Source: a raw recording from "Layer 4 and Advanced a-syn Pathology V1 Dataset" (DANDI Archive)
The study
Alpha-synuclein preformed fibrils, which seed Lewy-like aggregates, were injected into mouse primary visual cortex (V1). Neuronal calcium was then imaged in vivo, in layer 4 at 3-6 months and in Thy1-jRGECO1a mice at an advanced stage, 11-13 months after injection.

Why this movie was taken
It is one of many runs collected to follow V1 activity late after injection. It shows live Thy1-jRGECO1a mouse 1232, 11 months after injection, in a spontaneous activity run; the file does not say whether it got fibrils or was a control. Two-photon imaging of jRGECO1a, a red calcium indicator in excitatory neurons that brightens when they fire; it does not label aggregates. Left: fluorescence at fixed contrast. Right: same field, dF/F above each pixel's 30th percentile in this clip, black 0% to white +56%; fine speckle is noise and embossed edges are tissue motion. The clip covers 59.6 s in 150 frames, about 0.4 s apart, each averaging 4 raw frames taken at 10 Hz, from the middle of a 3000-frame run. Frames were rigidly aligned and smoothed, so brief events are blurred. No bleaching correction is stated; scale and depth are not given, and the picture may be rotated or mirrored.

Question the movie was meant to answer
Which parts of the field, if any, change in fluorescence during spontaneous activity, when, and are changes shared or separate?

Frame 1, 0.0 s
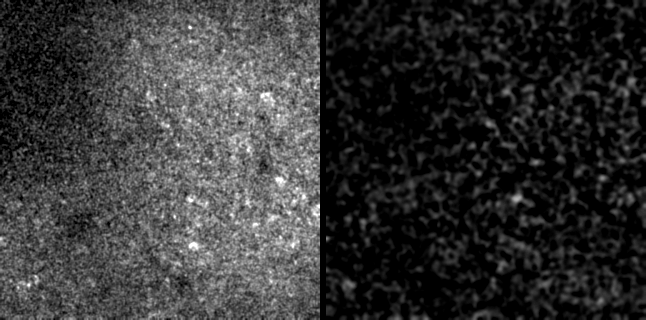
This is the living visual cortex of a mouse whose state, awake or anaesthetised, the file does not give, where excitatory pyramidal neurons carry jRGECO1a. When such a neuron fires, voltage-gated channels admit calcium, the indicator binds it and brightens, then dims as pumps and buffers clear the calcium. In V1 of Thy1-jRGECO1a mice the signal halves in about 0.11-0.18 s (PMC6181368), less than one 0.4 s sample, so a site that stays bright for seconds is probably still spiking. With no stimulus, firing comes from recurrent cortical circuits, thalamic input and brain state, so cells may fire alone or in shared bouts. In other work, seeded alpha-synuclein raised spontaneous activity and synchrony in mouse somatosensory cortex (PMC8643497); this run samples V1 11 months after injection, though the animal's group is unknown and aggregates are invisible here.

At the start, the network looks mostly quiet. Dendrites and axons probably make up the diffuse glow, with small bright spots and partial rings that may be somata whose nuclei exclude the indicator. The dim flank probably reflects a vessel shadow or poorer optical access, so silence there says little. One compact spot stands above the speckle in dF/F and matches a bright spot in the fluorescence, so a single cell or process may hold raised calcium. One frame cannot separate that from noise; no shared rise is evident.

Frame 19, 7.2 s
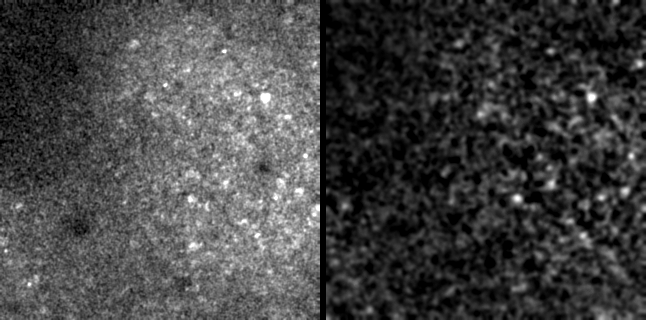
For the first six seconds the excitatory neurons mostly act separately. The small member of a cell pair beside the vessel-like gap rises from 0.8 s, sags by 3.2 s, climbs again to about 39% dF/F at 4.8 s and is fading by 6.0 s. With so fast an indicator this suits two spells of spiking rather than slow calcium clearance. A body near the field border is raised from 0.4 to 2.0 s, and other sites rise for about a second, two around 4 s and two around 6 s, as expected when sparse cortical firing recruits few cells at a time.

From 6.8 s the whole field brightens together, reaching about 8% in the well-lit neuropil and 5% in the dim flank at 7.2 s. One soma, until then a quiet ring and called the bright cell from here on, jumps to about 53% dF/F and looks solid, and the compact spot noted at the start rises too. Shared synaptic drive or an arousal change could do this. However, a point-like landmark in the upper tissue that had held steady loses nearly half its contrast, and some rings fade as others appear, so the brain probably shifted in depth. Because movement can both displace the brain and raise V1 firing, this frame alone cannot establish synchrony.

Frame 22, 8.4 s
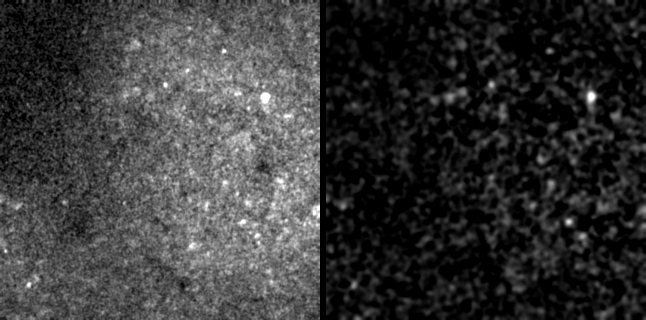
The shared rise subsides over about 1.2 s, with the well-lit neuropil falling from about 8% to 2-4% and most raised sites sinking into the speckle by 8.4 s. The indicator loses half its signal in under 0.2 s, so a decline this slow probably follows drive and spiking that taper off. The brain is probably still displaced: several ring-like and compact bodies stay missing, and the point-like landmark is as weak at 8.4 s as at 7.2 s. The neuropil therefore dims while the tissue has not yet returned, which makes depth alone a poor explanation for the brightening, although individual cells may still be leaving the focal plane.

The sites do not fade together. The bright cell stays at 50% dF/F or more throughout, and a short extension appears beside it from 7.6 s, possibly a process coming into focus or filling with calcium. One site deeper in the well-lit tissue is nearly lost by 8.0 s, while another becomes clearer by then and remains at 8.4 s. Sustained spiking in a few cells could explain this, but so could different positions relative to the shifting plane.

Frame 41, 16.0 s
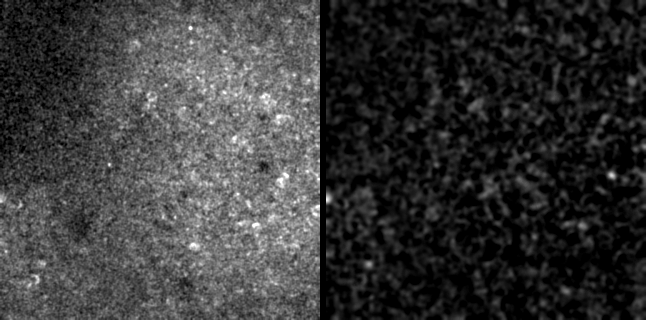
The excitatory network returns to mostly sparse activity, broken by one small shared rise. The bright cell falls through 9.6 s and is back to a resting ring, and the point-like landmark has regained its contrast. Single sites then rise in turn, one in the lower tissue at 10.0-10.4 s and a neighbour of the bright cell at 11.2 s, while the neuropil stays near baseline.

From 12.8 to 13.6 s the well-lit neuropil lifts by about 4-6%. The bright cell climbs to about 28% and looks solid again, and several bodies last seen at 7-8 s reappear around it. The landmark weakens by about a third at the same moment, so the brain probably shifts again toward the position it held during the first bout. The same cells may be recruited, brought into focus, or both.

The smaller pair member beside the vessel-like gap rises alone at 12.0-13.2 s and again from 14.4 to 16.0 s, probably from its own spiking. A site near a partial ring in the far, dimmer tissue climbs slowly from 14.8 s to about 24% by 16.0 s, which suits gradually increasing firing.

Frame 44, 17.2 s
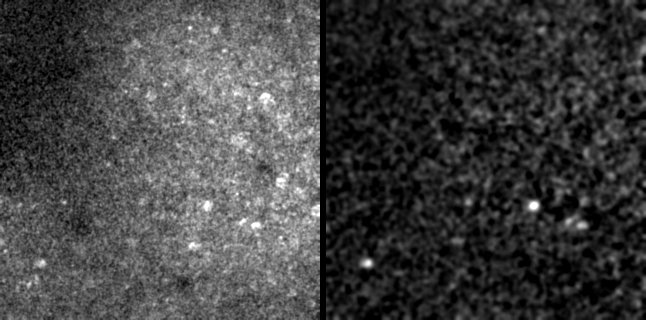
Excitatory neurons now become active in a staggered sequence, with a few cells rising strongly while others fall. A compact soma-like body in the well-lit tissue rises from 16.0 s, reaches about 30% at 16.4 s and holds near 47% at 16.8 and 17.2 s, which suits continued spiking that loads it with calcium faster than it can be cleared. The far-tissue site keeps climbing, to about 46% at 17.2 s, so its slow rise is probably real firing. A small cluster in the well-lit tissue strengthens later, gaining a second raised site at 17.2 s. Meanwhile, the pair member beside the vessel-like gap fades, and another site is raised only at 16.4 and 16.8 s.

By 17.2 s the surrounding neuropil has risen by about 5-8%, nearly as much as in the first bout, probably from growing shared input. The partial ring beside the far site loses some definition and the gap softens, so the plane may be shifting a little. However, the point-like landmark dims only slightly, and displacement explains this rise less easily than the one at 7.2 s.

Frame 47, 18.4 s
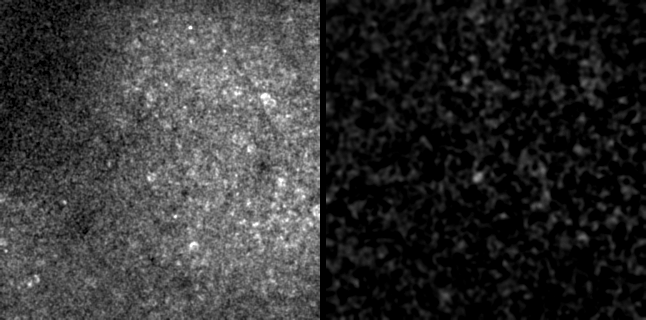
The excitatory network ends its staggered bout, and nearly all the raised cells drop out within about a second. They do not peak together: the far-tissue site is already fading at 17.6 s, while the soma-like body stays strong. One member of the small cluster strengthens as its partner weakens, the bright cell rises to about 36%, and a new site rises near the edge of the well-lit tissue. The neuropil holds near 8% in the upper tissue until then, halves at 18.0 s and is back near baseline by 18.4 s, when only one weak new site stands out. This suits separate cells firing on a brief wave of shared input, which then stops.

The fall is steep, but the indicator loses half its signal in under 0.2 s, so the end of spiking is enough to explain it. The soma-like body and far site also vanish from the fluorescence, as they must when their calcium falls, so this is not separate evidence of lost focus. Some partial rings sharpen, but the point-like landmark changes little. This bout is therefore better evidence of shared firing than the first.

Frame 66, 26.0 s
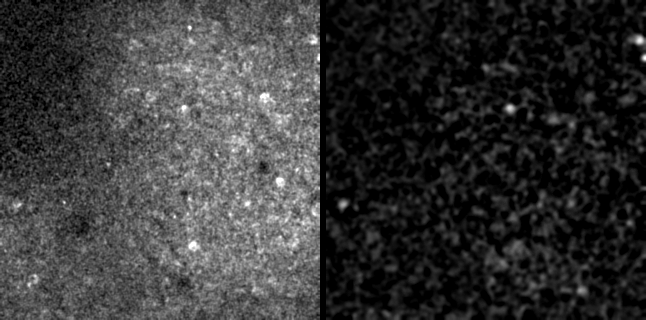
The excitatory network stays mostly in its sparse mode, with one small joint rise. The smaller member of the pair beside the vessel-like gap rises to about 41% at 20.0 s and is lost by 22.0 s, a fall slower than the indicator's own, so its spiking probably tapers off.

At 21.2-22.4 s the bright cell, a deeper site and then a neighbour of the bright cell rise within about a second of each other, on a neuropil lift of about 3-5%. The point-like landmark loses about a third of its contrast, and bodies last seen during the first bout reappear, so the brain probably moves to a similar displaced position again. The landmark then recovers.

Cells next take turns: a site in the lower well-lit tissue peaks at 23.2-23.6 s, and the far-tissue site rises to about 38% at 24.4-24.8 s. The partial ring beside it stays clear and the landmark is steady, so this second rise is probably real firing. Another site is raised from 25.2 s, and others join from 25.6 to 26.0 s while the neuropil stays low, so their overlap may be chance or weak common drive.

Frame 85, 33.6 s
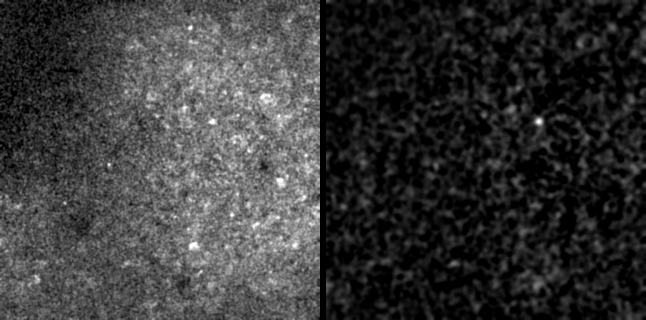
The excitatory network stays sparse, and the sites that overlapped at 26.0 s do not begin a shared bout: all have sunk into the speckle by 27.2 s and the neuropil stays near baseline. Cells then take turns. A small body beside the lower soma rises weakly at 27.2-27.6 s, followed by a strong rise in a neighbour of the bright cell, near 40% or more at 28.4-29.2 s and gone by about 30 s. A body in the mid-field tissue then rises strongly at 30.0-30.4 s, with a weaker site in the lower tissue. A body at the field border swells slowly from 29.6 s, peaks at 31.2 s and fades by 32.4 s. Finally, one compact body rises from 32.8 s, peaks at 33.2 s and is still strong at 33.6 s.

Several of these rises outlast the indicator's fast decay, so the cells probably fire repeatedly rather than once. The point-like landmark stays steady and the bright cell remains a quiet ring through 33.6 s. The plane is therefore probably stable, and these separate rises are among the better candidates for real firing.

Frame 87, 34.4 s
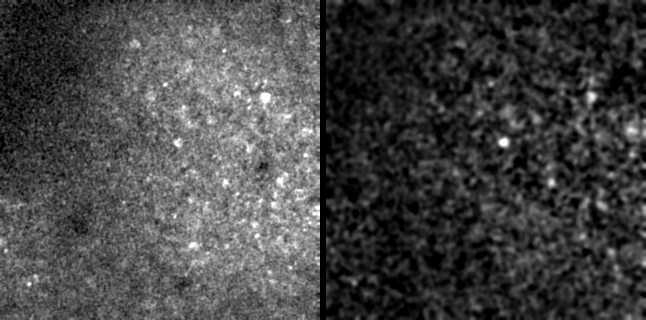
The excitatory network moves from one raised body to a field-wide bout within 0.8 s. The neuropil of the well-lit tissue rises by about 7% at 34.0 s and 9% at 34.4 s, and the dim flank brightens almost as much, as expected if many axons and dendrites share some input. A few cells fire hard enough to load their somata: a compact soma-like body and the bright cell begin to rise at 34.0 s, and both are near 50% by 34.4 s, joined by a deeper site and a patch near the field edge. The body raised at 33.6 s fades over the same samples, so it probably fired before the bout rather than in it.

The bright cell turns from ring-like to solid, partly because it fills with calcium. But the point-like landmark loses nearly half its contrast, and several small spots appear or vanish, so the brain has probably shifted again, much as at 7.2 s. Focus may exaggerate individual rises, while the spread of the brightening across the whole field favours shared drive, perhaps with arousal or movement behind both.

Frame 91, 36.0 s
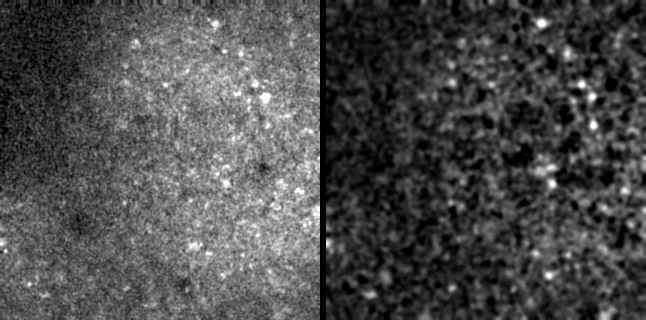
The excitatory network sustains its shared bout. The neuropil pauses near 8-9% at 34.8-35.2 s, then climbs to about 11-13% in the well-lit tissue by 36.0 s, with the dim flank also raised, so common drive is probably holding or growing. Above it, individual cells replace one another. The soma-like body stays strong at 34.8 s, weakens at 35.2 s and no longer stands out by 36.0 s, slower than the indicator's own decay and so probably tapering firing. A neighbour of the bright cell is strongest at 34.8 and 35.2 s, another site beyond the vessel-like gap peaks at 35.6 s, and a body near the field edge rises from 35.6 s. By 36.0 s several new bodies stand out around the bright cell.

The bright cell and the deeper site stay raised throughout, and a patch of tissue beside the latter strengthens from 35.2 s. Sustained local firing could do this. However, many spots beyond the gap disappear, a thin, vessel-like dark line sharpens and the point-like landmark weakens further. The brain is probably moving deeper into its displacement, and some of the exchange between cells may be bodies crossing the focal plane.

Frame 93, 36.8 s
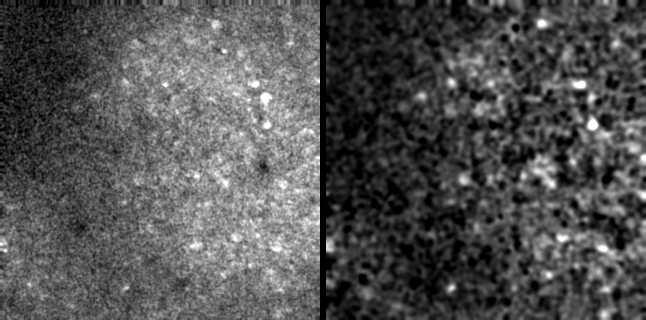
The excitatory network's shared bout is now at its strongest so far, with the well-lit neuropil raised by about 15% at 36.8 s and the dim flank by about 8%. Against that, a few cells stand out. One neighbour of the bright cell, already at 45% at 36.0 s, stays at or near 55% at 36.4 and 36.8 s, its soma compact and solid. That suits repeated spiking loading calcium faster than pumps can clear it. A second neighbour also strengthens and broadens, while the bright cell itself holds roughly level and only looks weaker against the brighter surroundings. The deeper site likewise stays raised as the patch around it grows. A soma in the lower well-lit tissue and a body bordering the dim flank join them.

The brain is probably also at its greatest displacement: the point-like landmark has almost vanished, and many small spots and the thin, vessel-like line blur or disappear. A different plane could explain some newly visible somata. It could also change the field brightness, so the size of the shared rise is uncertain even though its breadth is clear.

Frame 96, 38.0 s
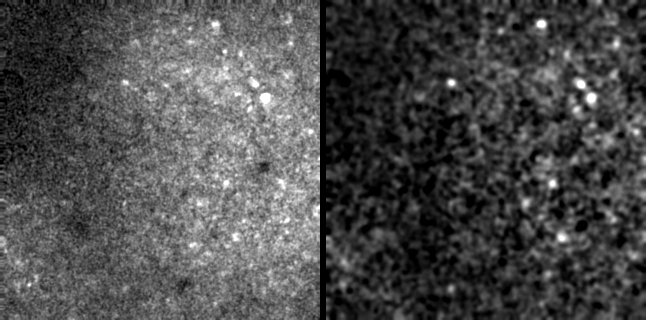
The excitatory network keeps its shared bout while strong activity passes between individual cells. The neuropil eases in the middle and lower tissue, from about 15% to 10-12% by 38.0 s, but stays near 15% in the upper tissue, so common drive has only partly receded. The soma in the lower well-lit tissue is at the top of the dF/F range at 37.2 and 37.6 s and only slightly lower at 38.0 s, probably a sustained burst of spikes. Its onset coincides with the brain's greatest displacement, however, so it may also have entered the focal plane.

Beside the bright cell, the neighbour that had climbed through 36.8 s fades stepwise over more than a second, too slowly for the indicator alone, so its firing probably tapers. The bright cell strengthens again by 38.0 s, and the second neighbour narrows but stays strong. The diffuse patch contracts while the compact site beside it persists, consistent with local neuropil quieting before the most active cells do. The point-like landmark begins to recover and other small spots sharpen by 38.0 s, so the plane is probably on its way back and contributes to this turnover.

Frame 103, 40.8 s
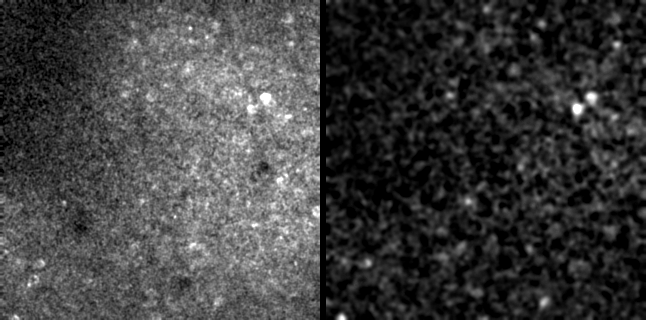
The excitatory network's shared bout continues and only then halves. The upper neuropil reaches about 17% at 38.4 s, its highest level so far, stays between 12 and 14% to 40.4 s and falls to about 8% at 40.8 s, with the middle, lower and far tissue lower but following. Common drive therefore probably lasts for most of this interval.

Above it, one neighbour of the bright cell is strong by 38.4 s as the other flanking body weakens. Separate sites follow in turn: one in the upper well-lit tissue at 38.4 and 38.8 s, a ring-like body deeper in at 38.8 and 39.2 s, a pair beyond the vessel-like gap at 39.2-40.0 s, and a body at the field edge at 40.0-40.4 s. Each lasts about as long as a short burst.

The bright cell stays at or near the top of the dF/F range throughout, so it probably spikes continuously, though smaller changes in it would be hidden there. Its neighbour dips at 40.0 s and returns by 40.8 s. The point-like landmark has regained much of its contrast by 40.8 s while the field is still raised, which shows again that displacement alone does not set the brightness.

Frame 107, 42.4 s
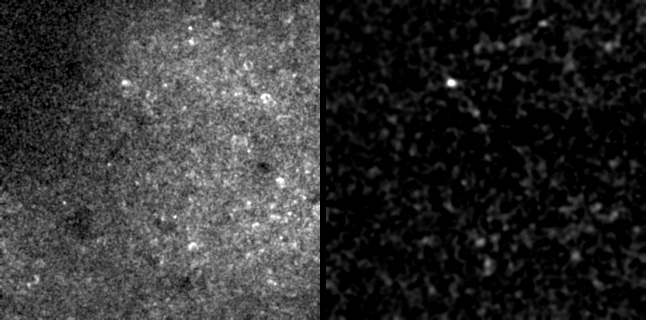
The excitatory network ends its eight-second shared bout. The well-lit neuropil is still raised by about 5-8% through 41.6 s, halves by 42.0 s and is at or below its starting level at 42.4 s. The bright cell and its neighbour are both strongly raised through 41.6 s, drop to about half by 42.0 s and are nearly gone at 42.4 s. This pace fits calcium clearance: the indicator loses half its signal in under 0.2 s, so even somata loaded for seconds can go dark within a sample or two once spiking stops. That both cells and the neuropil fall together suggests the loss of a common drive. The bright cell returns to a ring and new rings appear, so a small plane change may contribute, but the point-like landmark had already largely recovered and changes little here.

Three sites beyond the vessel-like gap, faint at 41.2 s, stand out together at 41.6 s, perhaps sharing input, but mostly fade by 42.0-42.4 s. A compact body bordering the dim flank then rises to about 50% at 42.4 s as the neuropil darkens, so it probably spikes on its own just after the shared bout ends.

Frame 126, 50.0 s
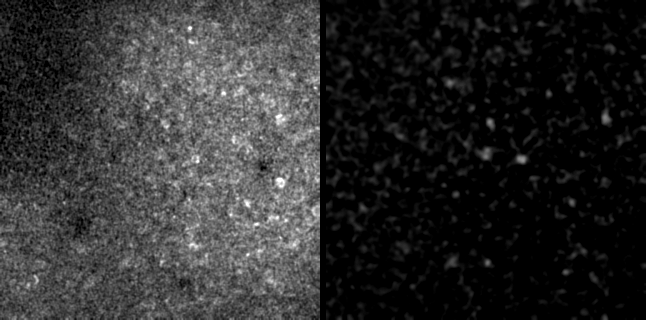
The excitatory network enters a quiet period, with one cell repeatedly active and the whole field dimmer than before the long bout. By 44 s the fluorescence lies about 6% below its earlier level and stays 6-7% below to 49 s. Reduced firing after prolonged activity could do this, but so could vessel dilation absorbing light, which alters two-photon signals in V1 (PMC12119086), or a slow depth change.

The compact body bordering the dim flank stays strongly raised from 42.4 to about 44.0 s, weakens gradually, is nearly lost by 46.8 s, returns at 47.6 s, peaks near 44% at 48.0-48.4 s and falls to a small remnant by 49.6 s. The indicator clears far faster than these declines, so the cell probably fires two long, tapering trains. The surroundings stay dark and the point-like landmark is mostly steady, which makes this one of the better cases of independent firing.

One site in the upper well-lit tissue climbs to a peak at 44.4 s, with smaller sites beside it, and is gone by 46.4 s. Single sites rise elsewhere at 43.6 and 48.8 s. Several scattered sites rise modestly from 49.6 s and remain at 50.0 s, perhaps a little shared firing.

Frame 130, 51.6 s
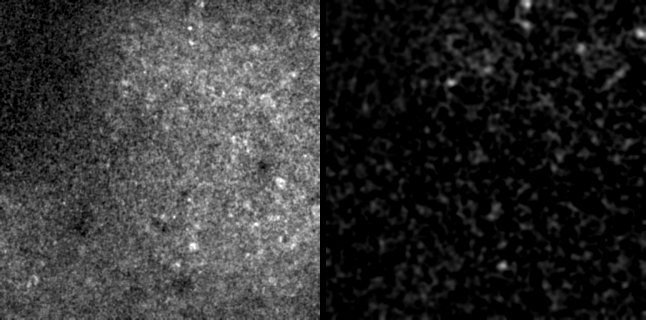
The excitatory network hands activity from one scattered group to another, then begins a regional rise. The modest sites of 50.0 s weaken by 50.4 s and are mostly lost by 50.8 s, probably as their firing tails off. Cells near the field border then take over: one starts faintly at 50.4 s, a second is clear from 50.8 s and strong by 51.2 s, and a third joins at 51.2 s, all still raised at 51.6 s. Between them, an oblique streak lengthens and strengthens, possibly a dendrite filling with calcium, though a process moving into focus would look the same. Neuropil in the upper well-lit tissue lifts from its low level at 51.2 s and more by 51.6 s, with smaller recoveries elsewhere, as shared input to that region would produce, and two separate bodies now stand out elsewhere.

Some bodies that were bright at 50.0 s vanish, the prominent ring near the vessel-like gap dims, and a new dark gap opens deeper in. The point-like landmark weakens only slightly by 51.6 s. The plane may be starting to shift, but the border cells' first rise probably precedes most of it.

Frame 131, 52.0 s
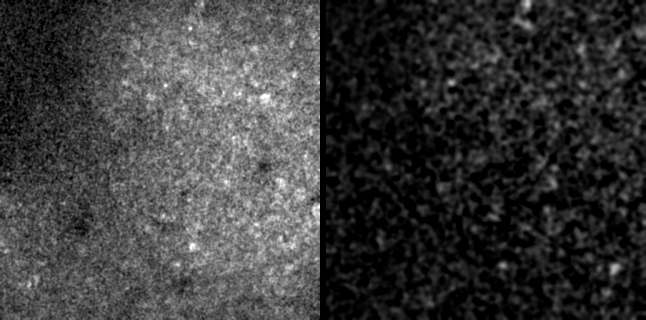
The excitatory network's regional rise now spreads through the neuropil while the cells that led it weaken. The upper well-lit neuropil gains about 6% within 0.4 s, the middle a similar amount and the lower tissue and dim flank about 4%, clearly broader than at 51.6 s. Many axons and dendrites receiving shared input would produce this. The dim flank's weak light hides its share in dF/F, but its fluorescence rises as well.

The individual cells do not all follow it. Two of the three near the field border begin to fade, the third persists, and a separate body rises in the lower well-lit tissue. The oblique streak shrinks to a short remnant within 0.4 s; the indicator can dim that fast once spiking stops, so a quieting dendrite remains as plausible as a process crossing focus. Several resting bodies also blur or change shape and the point-like landmark weakens further, so movement, perhaps accompanying arousal, probably begins with the rise and contributes to this exchange.

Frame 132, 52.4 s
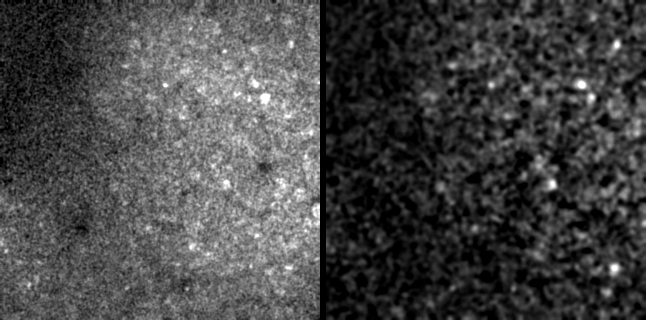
The excitatory network's diffuse rise strengthens, and a new set of cells now stands out above it, the clearest joint rise of neuropil and cell bodies since the long bout ended. The neuropil reaches about 12% in the upper well-lit tissue, 10% in the middle and 6-7% in the lower tissue and dim flank, as broad synaptic drive or arousal would produce. The bright cell and one neighbour rise together, the neighbour most strongly, while another body toward the field edge joins them. A deeper body and the lower one, both already raised at 52.0 s, strengthen to about 50%, so these cells probably spike on the shared drive.

Participation is still selective: the cells at the field border that led the rise no longer stand out from the neuropil. The point-like landmark falls to less than half its usual contrast, and the cells that appear include several of those raised in the earlier bouts. The brain has probably shifted again toward the same displaced position. Focus may therefore help select which somata are seen, and could add to the field brightness, while shared drive remains the simpler source of so broad a rise.

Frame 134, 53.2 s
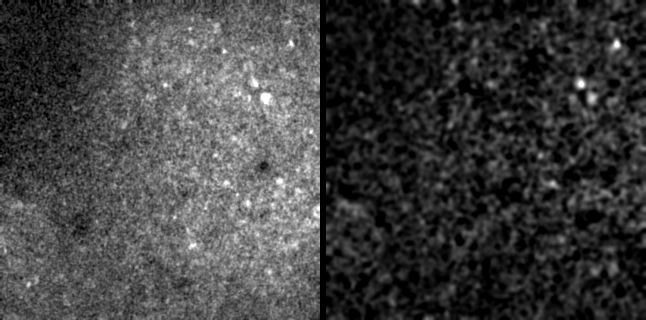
The excitatory network's shared rise begins to end, leaving a small group of cells raised around the bright cell. The neuropil holds at 52.8 s, then falls by about a third across the well-lit tissue by 53.2 s, while the far, dimmer tissue is still edging up. The cells leave at different times: the lower body is already declining at 52.8 s while the neuropil is still up, and the deeper body stays near 50% until then and drops to about 32% at 53.2 s. The bright cell, its neighbour and the body toward the field edge stay raised throughout, with a second flanking body faintly visible from 52.8 s. Broad drive ebbing while a few cells keep spiking would suit this, since the indicator itself would not hold them up for 0.4 s.

The neuropil's fall is not too fast for calcium: it is slower than the indicator's own decay. The point-like landmark is at its weakest of this bout at 52.8 s and has begun to recover at 53.2 s, so the brain is probably starting to return and may also carry some cells out of focus.

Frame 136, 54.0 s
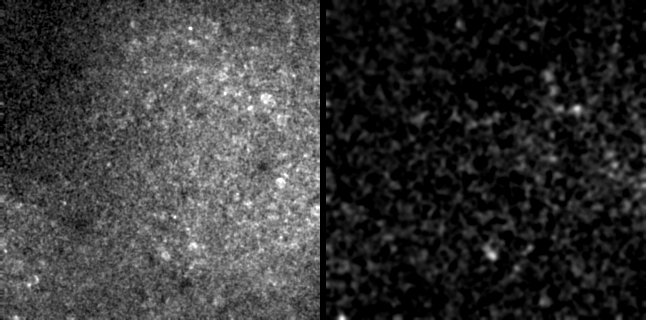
The excitatory network finishes the shared bout as the group around the bright cell drops out, leaving sparse activity in different cells. The neuropil falls to about 2-5% by 53.6 s and lower still in most of the well-lit tissue by 54.0 s. The bright cell's neighbour and the body toward the field edge weaken sharply by 53.6 s and have essentially gone by 54.0 s, as does the bright cell. This suits spiking that stops as the common drive fades, with the fast indicator following within a sample.

Two small bodies, faint at 53.6 s, strengthen to nearly 40% as the group fades: one beside the bright cell and one next to the lower soma. Late or separate spiking could explain them. They brighten in the fluorescence as well, the lower one with a ring-like outline, which is what a calcium rise in a soma would show and so does not by itself point to focus. However, the point-like landmark regains its contrast over the same samples, and the bright cell and the gap-side cell change from solid to ring-like. The brain has probably returned to its resting plane, which may have hastened some decays and helped reveal the two bodies.

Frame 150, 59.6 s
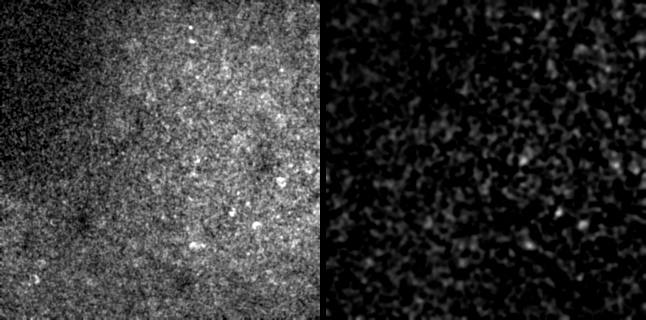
The excitatory network ends the clip in its sparse mode, with separate cells rising in turn and no return of the broad neuropil rise, which stays within about 2% of baseline. The two small bodies that strengthened at 54.0 s have largely faded by 54.8 s, while the point-like landmark is steady, so brief late spiking is at least as likely as focus. A pair of sites near the gap-side cell then rises and persists weakly to 56.0 s.

The clearest event is a compact body at the field border, the one that swelled at 31.2 s. It rises from 55.2 s to about 46% at 56.0 s, sags to about 33% at 57.2-57.6 s, climbs again to about 41% at 58.0-58.4 s and is falling at 58.8 s. The indicator would dim in a fraction of a second, so this suits renewed spiking in two spells rather than one burst being cleared.

Small sites appear at 56.8 and 58.4-58.8 s, and several scattered ones at 59.6 s. The last group is weak evidence for shared firing: that sample is grainier than those before it, and the bright cell nearly vanishes as the gap softens, so the plane may be shifting slightly.

